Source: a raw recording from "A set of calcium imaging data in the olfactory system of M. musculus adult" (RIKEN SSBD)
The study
Two-photon GCaMP imaging of the adult mouse olfactory system (sensory neuron cell bodies, their axon terminals in glomeruli, and mitral/tufted cells), made to compare activity during nasal airflow and during odors at several dilutions.

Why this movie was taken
It is one trial of a concentration series that also includes a blank, 'Hex' and other dilutions. A living, tracheotomized mouse expresses the calcium indicator GCaMP3 in mitral/tufted cells of the olfactory bulb (dendrites in glomeruli, inferred). The odor is butyric acid 1:900 (inferred from the file label), with artificial sniffing, one cycle per 0.6 s (inferred). Both panels show the same 509 x 24 µm strip, 0.66 µm per pixel. Top: fluorescence in gray, lightly smoothed. Bottom: dF/F against the mean of 48-53 s, 4 µm blur: black no change, red +30%, yellow +80%, white +150% or more, blue -25%, cyan -50%. 207 frames, 0.106 s apart, each the mean of 3 scans, cover 48.0-69.8 s of a 73 s recording. Stimulus times were not recorded; odor onset at about 55 s is inferred from other trials. No breathing trace, and no motion, bleaching or detector-offset correction; the strip shows only a narrow slice of tissue.

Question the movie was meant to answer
Does fluorescence along the strip change around the time of the odor, and if so where, when and in which direction?

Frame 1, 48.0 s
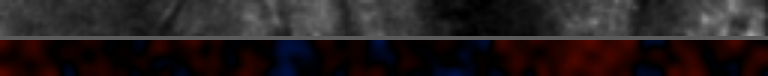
Mitral and tufted cells, the olfactory bulb's output neurons, are being filmed here in a living mouse, probably through the dendritic tufts they send into glomeruli. Each glomerulus collects axons from sensory neurons sharing one odorant receptor. Those axons release glutamate onto the tufts, while periglomerular and other local interneurons restrain both sides of the synapse. Calcium entering the active dendrites brightens GCaMP3, so a rise reports excitation; a fall can mean that ongoing firing has been suppressed. In other work, sensory neurons also respond to airflow itself, so artificial sniffing may already be driving a rhythm before any odor. Butyric acid should test which glomerular outputs are excited, inhibited or left alone.

At this moment the tissue is in its pre-odor state. Indicator-bearing neuropil forms textured patches, probably parts of glomeruli, separated by darker gaps that may be vessels or sparsely labelled tissue; a broad one lies right of centre. Calcium stands close to its baseline mean, with weak increases, broadest in the patch just beyond that gap, and a few small decreases. These could reflect sniff-coupled or spontaneous activity, but one frame cannot separate that from noise or slight brain movement, especially where resting fluorescence is low.

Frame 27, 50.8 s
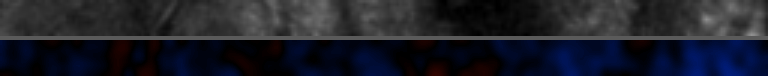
The mitral/tufted output remains in its pre-odor state, with no lasting rise or fall in calcium, but it is not silent: it pulses weakly about every 0.6 s, the inferred artificial sniff cycle. The pulses are clearest in the far right dendrites, which peak near 48.6, 49.2, 49.8 and 50.4 s and sink to about 5-8% below their mean in between. The patch just beyond the broad gap keeps the same beat, so its early increase does return, reaching about +11% at 50.5 s. The weak negative state at 50.8 s is one of the troughs.

The far right peaks come slightly ahead of the patch's. A blank trial of the same tissue shows the same weak rhythm, so it needs no odor. Airflow-driven sensory input is the likely source, because this tracheotomized mouse does not breathe through its nose; a small sniff-linked movement could contribute to swings this shallow. The tissue between the two left-hand patches also brightens by up to about +9% at 48.5 and +7% at 49.2 s, too briefly to be a lasting response. An odor response will have to outlast or exceed these swings.

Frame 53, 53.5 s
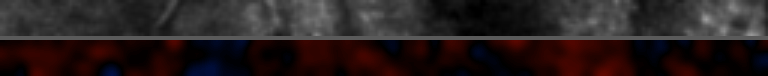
The mitral/tufted dendrites are still in their pre-odor state: calcium swings weakly around baseline at the inferred sniff rate and no region holds a rise or fall. The patch just beyond the broad gap peaks at 51.2, 51.7, 52.3, 52.9 and 53.5 s, by about 3-7%, and falls up to 9% below its mean in between. The far right dendrites beat just as regularly, so neither is unusually variable.

The two neighbours are locked to the same cycle but offset: the far right leads by about 0.1 s. That explains moments such as 52.1 s, when the far right and its dim border are already up while the patch is still down, with the switch falling at the tissue boundary. Separate glomeruli receiving airflow-driven input at different sniff phases would do this; a uniform brightness change could not, although a tilting movement might. The shared dip at 52.6 s and rise at 53.5 s are cycles in which most of the strip moves together. An odor response must persist beyond these reversals.

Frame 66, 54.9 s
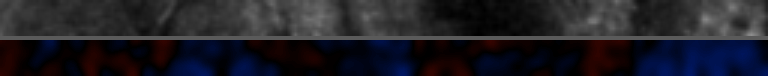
The mitral/tufted dendrites still show no lasting odor response, and the 0.6 s rhythm continues unbroken up to the expected odor time. The patch just beyond the broad gap peaks at 53.5, 54.1 and 54.7 s; the last two, about +12-13%, are only slightly above the strongest earlier ones. The far left brightens by a few percent at the same moments, and the far right dendrites peak about 0.1 s earlier, so all of them share one pacemaker.

The spacing matches the inferred artificial sniff cycle, and it also appears when no odor is given, so airflow probably drives a little sensory input to these dendrites with each cycle. In other work, mitral and tufted cells lock to the sniff rhythm in calcium imaging as well as in spikes (PMC7378796). Such shallow modulation does not require GCaMP3 to return fully to rest between sniffs, though rhythmic focus shift could still add to it.

The far right patch dips at 53.7, 54.3 and 54.9 s. The latest dip is another trough of the rhythm, not inhibition.

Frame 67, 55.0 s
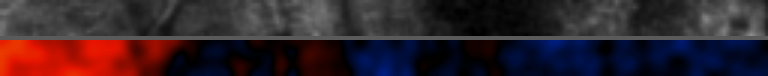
The mitral/tufted dendrites at the far left have abruptly become excited, the first change well beyond the baseline swings. Calcium there climbs from just above its mean to roughly 25-40% above it within about 0.1 s, and the resting texture brightens too. The rise fills some 110 µm, about the width of one glomerulus, and ends near a thin oblique dark line that is probably its border. The dendrites beyond stay near baseline.

The timing fits the inferred odor onset: butyric acid has probably activated sensory axons converging here, whose glutamate depolarizes many tufts together and opens calcium routes such as NMDA receptors and voltage-gated channels. The rise also falls between the expected 0.6 s beats, so it is not simply another baseline peak. A focus shift would have to be large yet stop at that border, which is unlikely, but one time point cannot show persistence.

Weak decreases across much of the middle and right are still within baseline range, so they do not yet show lateral inhibition.

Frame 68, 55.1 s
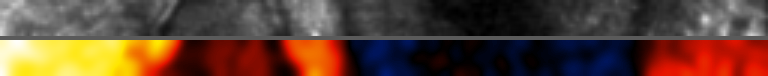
Butyric acid is now probably recruiting several glomerular outputs, in sequence rather than all at once. In the far left dendrites, calcium has climbed on to roughly 70-120% above baseline, so their excitation is real and still building. About 0.1 s behind them, a narrow patch left of centre, some 40 µm wide, jumps to about +45%, and the far right patch with its dim border turns from slightly negative to about +20-30%. The far right led the far left in the baseline rhythm and now follows it, so this order is new. It may reflect different receptor affinities, so that sensory axons reach effective firing at different times, or local inhibition delaying some tufts.

In a blank trial the far left rises by only about 10% and the far right stays within 10% at this moment, so most of the change depends on odor; the narrow patch, which reaches +15-20% there, may also react to the air switching.

The patch just beyond the broad gap stays slightly below its mean between rising regions, so whole-field focus shift becomes unlikely. Every output shared the 0.6 s beat, so the rhythm did not mark who would respond first. The tissue between the two left-hand patches rises only slightly, perhaps through weak input or out-of-focus light from its neighbours.

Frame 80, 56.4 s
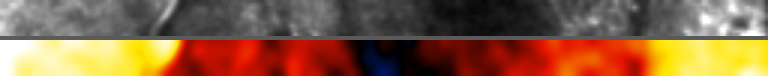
The glomerular outputs now follow different time courses, so butyric acid is probably evoking several responses rather than one shared signal. The far left dendrites exceed +150% from 55.3 to 56.1 s, then begin to decline. The narrow patch peaks near +140% at 55.5 s and halves in about 0.4 s with almost no sniff pulse on the way down, so its drive has probably nearly stopped, through periglomerular inhibition or reduced sensory release. Sniff-paced pulses do appear in the far right dendrites, which peak at about +50, +94 and +103% at 55.2, 55.7 and 56.3 s and fall to +30-60% in between.

The patch just beyond the broad gap answers late and also in pulses: it stays slightly low, without its usual beat, until 55.6 s, rises to about +12% at 55.8 s, sinks back by 56.1 s, then reaches +40% at 56.4 s. Input recruited over successive sniffs would do this; in other work higher odor concentrations can recruit glutamate input with repeated inhalations (PMC8059884).

Tissue between the left-hand patches pulses to about +45% and outlasts the narrow patch's fall, so scatter alone cannot explain it. The area left of the gap sits flat at about -2% with its beat gone, whereas in a blank trial it rises, so its airflow-driven activity is probably weakly suppressed.

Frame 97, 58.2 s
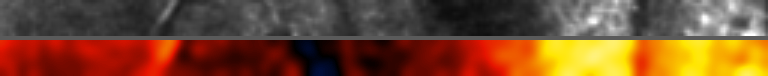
Excitation has shifted across the glomerular outputs, from early responders to a late one, and the active dendrites now follow individual sniffs. The far left dendrites fall steadily from above +100% to about +20-30% by 58.2 s, while the patch just beyond the broad gap builds over successive pulses, +55, +85, +98 and about +100%. That confirms its late response and argues that the odor is still being delivered. The far left decline therefore probably reflects receptor adaptation, depressed axonal release or growing local inhibition; in other work sniff-by-sniff glutamate input often becomes strongly adapting at higher odor concentrations (PMC8059884). The dim gap beside the patch rises with it, so some of the same glomerulus's processes, or light from them, reach into it.

The far right dendrites peak near 56.3, 56.9, 57.4 and 58.1 s, close to the inferred 0.6 s cycle, and the neighbouring patch follows each peak by about 0.2 s. That lag was only about 0.1 s before the odor, so odor has moved their relative timing within the sniff. The tissue between the left-hand patches peaks about half a cycle away, as differently timed inputs could produce. The falls are fast but within what calcium and indicator can show here: the narrow patch's response halved in about 0.4 s.

The area left of the gap is back near its mean, still without a clear beat.

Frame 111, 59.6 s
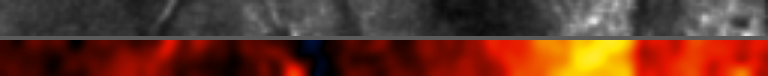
The far left output has nearly finished its response while the two right-hand outputs stay excited, each pulsing with every sniff. The far left dendrites ease from about +20-30% to about +10%, as expected if their drive has fallen and calcium is being cleared. The patch just beyond the broad gap swings between about +55% and +107%, so odor drive there probably persists. The far right dendrites swing between about +80% and +30%; their low value at 59.6 s is a trough, and their peaks have hardly declined.

The two outputs keep step at a fixed offset. The far right peaks at 58.1, 58.7 and 59.2 s and the patch at 58.3, 58.9 and 59.4 s, a lag of just under 0.2 s. This is why one can be high while the other is low, as at 58.4 and 58.9 s. Sensory input reaching the two glomeruli at different sniff phases, or inhibition shaping when each can fire, could set the offset. A shared tilting movement would be expected to hold its baseline timing, and the offset has roughly doubled since the odor began.

Left of centre, a weak decrease stays put beside a small increase, a pairing that suggests a slight tissue shift more than inhibition.

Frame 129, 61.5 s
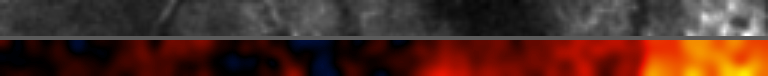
Excitation of the patch just beyond the broad gap is ending, probably because odor delivery has stopped, while the far right output continues. The patch peaks at about +100% at 60.1 and 60.7 s, but its next sniff pulse, at 61.2 s, reaches only +58%. It then falls to about +20% by 61.5 s, halving in roughly 0.2 s, with no pulse to interrupt the fall. That is close to free clearance: in trials with another odor, the far left signal also collapses from about this time, halving in about 0.35 s. A common end near 61.3 s points to odor offset.

The far right dendrites continue to pulse about every 0.6 s, peaking near +77% at 59.9, 60.5 and 61.0 s and dropping to about +30-35% between. They still lead the patch by just under 0.2 s, so the two outputs stay in step until the patch fades. Slower odor clearance or higher receptor affinity could sustain the far right, and local inhibition of the patch could also divide them.

The far left dendrites are essentially back at baseline. Weak decreases left of centre remain too small and edge-linked to establish inhibition.

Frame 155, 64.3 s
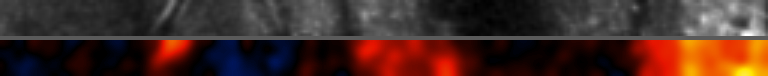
The glomerular outputs have now separated: excitation has ended in the patch just beyond the broad gap but persists, and at first strengthens, in the far right dendrites. The patch returns to baseline by 62.0 s and resumes its weak sniff beat there, between about -8 and +4%. The far right pulses instead grow, from about +77% to +87, +92 and +94% by 62.8 s, and the troughs fill in from about +35% to +60-65%; both then decline, reaching about +52% at 64.3 s. Odor lingering at high-affinity receptors could sustain the drive, and release from local inhibition as other outputs fall silent could fill the troughs. The far right peaks now run about 0.24 s ahead of the patch's beat, so its timing has moved earlier in the sniff again.

The area left of the gap is recovering: its beat returns and its peaks grow from about +8 to +21%. A blank trial shows no such rise, so odor offset has probably released or excited it.

Decreases over the left half are only about 2-5%, too shallow to show post-odor suppression. A rise of up to +30% hugs the oblique border. It is odor-linked, being absent in a blank trial, but it follows an edge, so a small tissue or vessel shift may contribute.

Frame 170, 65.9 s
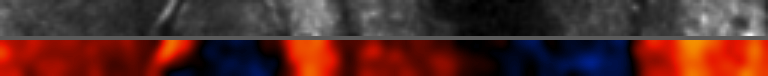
The output in the narrow patch left of centre has become excited again, a second, late response in dendrites that answered early and briefly. It builds in sniff-paced pulses: calcium peaks at about +14% at 64.8 s and +35% at 65.5 s, falls to about +20% at 65.7 s and is back near +40% at 65.9 s. The whole patch brightens with its texture in place, so calcium fits better than drift. As leftover odor clears, sensory axons may recover from adaptation, or periglomerular inhibition may lift. Some mitral/tufted cells are known to respond to falling odor concentration (PMC6397952). Renewed airflow drive alone is less likely, because a blank trial shows no late rise.

The far left dendrites begin to pulse at the same sniffs, +5, +10 and about +18% at 65.9 s, still too weak to call a second response. The area left of the gap pulses too, between about +10 and +24%, so its rise is sustained.

The far right pulses shrink from about +70% to +50%, so its prolonged excitation is waning.

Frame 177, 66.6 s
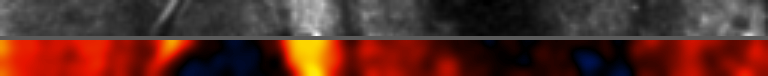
The two glomerular outputs that answered the odor first are now both active again, as the prolonged far right response fades. The narrow patch's second response climbs to roughly +65% at 66.1 s, eases to about +40%, then returns to about +70% by 66.6 s. Peaks about 0.6 s apart suggest that each sniff adds a pulse of input. The far left dendrites sag to about +7% at 66.3 s, then rise to about +30% across most of their width by 66.5-66.6 s, strengthening the case for a second response there.

Shared reactivation of the early responders could mean recovered sensory release as odor clears, or a post-odor rebound from local inhibition.

The far right dendrites pulse to about +40% at 66.3 s and fall to +15-20% by 66.6 s, now almost exactly opposite the narrow patch. Before the odor all these outputs beat within about 0.15 s of each other. A blank trial keeps that close timing to its end, so the opposition reflects an odor-driven move of the far right pulse to an earlier part of the sniff more readily than tilting tissue.

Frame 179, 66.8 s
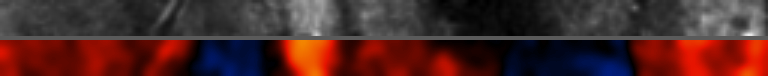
The second response of the two early-responding outputs comes in short pulses, and these frames catch one ending. The narrow patch's dendrites fall from about +70% to +45%, still well above baseline, so much of their calcium remains raised between inputs. The far left dendrites fall from about +28% to +16% within 0.2 s. That is brisk for GCaMP3, but comparable to the fall when the patch beyond the gap lost its odor drive, so an interrupted input can explain it without movement.

As these two fall, the far right dendrites rise from about +17% to +26%. This is their own sniff pulse, now arriving in the others' pause, and it is smaller than the one before, so their response is still fading.

The patch just beyond the broad gap dips to about -5%, the trough of the weak airflow beat it has shown since before the odor, so this is not evidence of post-odor inhibition.

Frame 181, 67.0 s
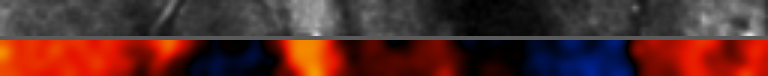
The far left dendrites have been excited again, which strengthens the case that this early responder has a real second response. Calcium there stays near +15% through 66.9 s, then jumps to about +35-45% by 67.0 s across most of the patch, fading toward the oblique border. This already exceeds the 66.5-66.6 s high while still rising, and the abrupt, patch-wide start resembles the odor onset, as expected if converging sensory axons release glutamate onto many tufts together. The narrow patch bottoms out near +37% at 66.9 s and turns up to about +50% in the same step, so a shared sniff-timed input is plausible; the previous rise began about 0.6 s earlier.

The far right dendrites reach a small peak of about +30% at 66.9 s and start down as the left-hand outputs rise, keeping their opposite phase.

The patch just beyond the broad gap is about 8-9% below baseline, no deeper than its pre-odor sniff troughs.

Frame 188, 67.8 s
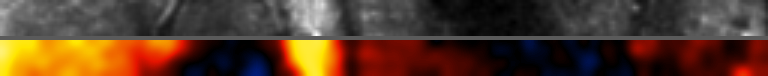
The two early-responding outputs are now strongly reactivated, with excitation building from one sniff to the next. Calcium in the far left dendrites peaks at about +45-50% at 67.2-67.3 s, sags to about +25%, then climbs to about +65-70% by 67.8 s, confirming a lasting second response. The narrow patch follows, at about +90%, +55-60% and again near +85-90%. The 0.6 s spacing fits the inferred sniff cycle well, so each inhalation probably triggers sensory release onto these tufts. Their stronger drive could reflect recovered release as residual odor clears, or fading inhibition. In a trial with three times more butyric acid the same late response appears, but the far left starts later and stays weaker, as slower recovery from a stronger stimulus would predict.

The far right dendrites do the reverse, falling to about +10-15% at both left-hand peaks and regaining about +28% between them. The area left of the gap keeps the left-hand timing and the phase it had before the odor, so it is the far right pulse that has moved within the sniff, and tilt is not needed to explain the opposition. The patch beyond the gap nears baseline at each left-hand peak, so its shallow dips are not steady inhibition.

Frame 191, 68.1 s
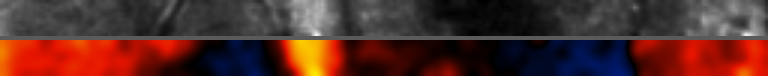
The two early-responding outputs are coming down from their latest pulse, one after the other, probably in the pause between sniffs. Calcium in the far left dendrites falls from about +65-70% to +30-35% in 0.3 s, in graded steps that calcium clearance and GCaMP3 decay could produce once sensory release pauses. The narrow patch peaks at about +90% at 67.9 s, about 0.1 s after the far left, and eases to about +80% and then +65%. It lagged the far left at odor onset too, so its input may arrive slightly later, or its calcium may clear more slowly.

The far right dendrites rise from about +10% to +26% as the far left falls, repeating the opposition. The patch just beyond the broad gap dips only to about -6%, an ordinary sniff trough, with a sharp border between it and its rising neighbour. The two sides of that border are therefore beating at different phases, as separately driven glomeruli would.

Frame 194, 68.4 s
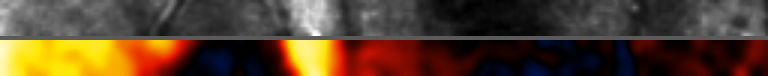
A new pulse of excitation has reached the two early-responding outputs, about 0.6 s after the last, and it builds on calcium left from earlier pulses. Calcium in the far left dendrites climbs from about +32% to +48%, +71% and then roughly +80% by 68.4 s, above the previous peak. The narrow patch rises from about +65% to +100%. If each sniff releases glutamate before GCaMP3 and calcium recover, the responses would sum this way; recovering release or fading inhibition could also strengthen each pulse. The far left is well under way at 68.2 s while the narrow patch has barely turned, so the narrow patch's short lag appears on the rise as well as the fall. That favours slightly later input, in addition to any slower clearance.

The far right dendrites decline in steps from about +26% to +7%, while the patch just beyond the broad gap recovers from about -8% almost to baseline. The oblique border and neuropil texture stay in place, so movement poorly explains the growing left-hand peaks or this opposite timing.

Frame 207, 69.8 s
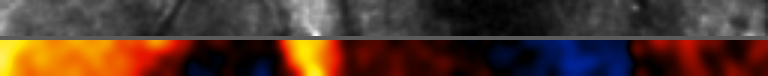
The two early-responding outputs remain strongly excited as the movie ends, so their second response has not run its course. The far left dendrites pulse with each sniff: calcium drops from about +80% to +42% at 68.7 s, peaks near +86% at 69.0 s, falls to about +46%, then peaks near +92% at 69.6 s before easing to about +60%. Each peak exceeds the last by less than before, so the build-up is levelling off. The narrow patch also pulses, between about +60 and +90%, but its peaks slip from about +100% at 68.4 s to +91 and +83%, so it has passed its maximum while the far left is still growing.

The far right dendrites again move oppositely, reaching about +17% at 68.7 and 69.3 s and only +3-5% in between, so their long response is nearly over. The patch just beyond the broad gap swings between about -9 and +3% with the sniff, averaging a few percent low. A blank trial drifts down about as much by this time, so no lasting inhibition is shown.

The late excitation is absent in the blank, so airflow alone does not cause it. Whether clearing odor, recovery from adaptation or rebound from inhibition drives it cannot be settled without stimulus times and inhibition measurements.

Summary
Mitral and tufted cells carry the olfactory bulb's output. Odor-activated sensory axons release glutamate onto their glomerular dendrites, local interneurons restrain both, and GCaMP3 reports the resulting calcium. From 48.0 to 54.9 s these dendrites beat weakly, within about 13%, at the inferred 0.6 s sniff rate, as they also do in a blank trial. At 55.0 s the far left output became excited, and at 55.1 s the narrow patch left of centre and the far right output followed. The far left exceeded +150% until 56.1 s, then returned almost to baseline by 61.5 s; the narrow patch peaked near +140% at 55.5 s and fell quickly. The patch beyond the broad gap responded from about 56.4 s, pulsed with each sniff and collapsed from 61.2 s, probably at odor offset. The far right pulsed throughout, strengthened again around 62-63 s and faded after 64 s, while its pulse moved steadily earlier in the sniff. From about 65 s the two early responders were reactivated in sniff-paced pulses, with the far left reaching about +92% at 69.6 s. Adaptation, inhibition and different receptor affinities could shape these courses, but none was measured.

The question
Fluorescence does change around the inferred odor time, mainly upward and in distinct regions. The 48.0 s frame shows the baseline; 55.1 s shows the far left, narrow patch and far right rising while the patch beyond the gap is slightly low. By 61.5 s the far left is near baseline, the patch is collapsing and the far right remains high. The 67.0 and 69.8 s frames show both early responders active again. A blank trial of the same strip keeps the sniff rhythm but gives only a small transient from 55.1 s, about +10% in the far left, +20-25% in the far right and +36% in the narrow patch, and no late rise. A threefold stronger butyric acid trial repeats the whole sequence. Odor is therefore well supported as the cause, though the narrow patch may also react to the air switching. Decreases are weak: just after onset the area left of the gap lost its beat, probably through mild suppression. The later few-percent low in the patch beyond the gap is matched by the blank and shows no inhibition. Stimulus times are still inferred.

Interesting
1. The early responders fall silent while odor is apparently still present and return about 4 s after it ends. Its reality is fairly certain: it is absent in the blank and recurs at 1:300, where the far left returns later and weaker; 'Hex' trials give only a small late rise in the narrow patch and none in the far left. Recovery from adaptation as odor clears is my guess; rebound from inhibition is the alternative. In other work glutamate input often adapts strongly at higher odor concentrations (PMC8059884), and some mitral/tufted cells respond to falling concentration (PMC6397952). Sensory-axon imaging during logged odor steps, and local GABA receptor block, could separate these.

2. Odor shifts sniff timing. The far right leads the patch beyond the gap by about 0.08 s before odor, 0.18 s during it and 0.24-0.3 s afterwards, ending opposite to the other outputs. I am confident in the shift: it recurs at 1:300, and the blank stays at 0.06-0.08 s throughout. Tissue movement is an unlikely cause, since measured sideways sniff-linked motion is under about 0.3 µm, although focus was not measured. Whether the pulse truly advances or sniffs come to suppress it is unknown. Varying the sniff cycle, with a calcium-insensitive reference label, would test this.

3. The patch beyond the gap responds about 1.3 s late and recruits over several sniffs, possibly because its receptors bind butyric acid weakly. It starts earlier and grows larger at 1:300 and does not respond to 'Hex', which fits but does not prove low affinity. A wider concentration series with paired sensory-axon imaging would show whether the delay is already present in the input.

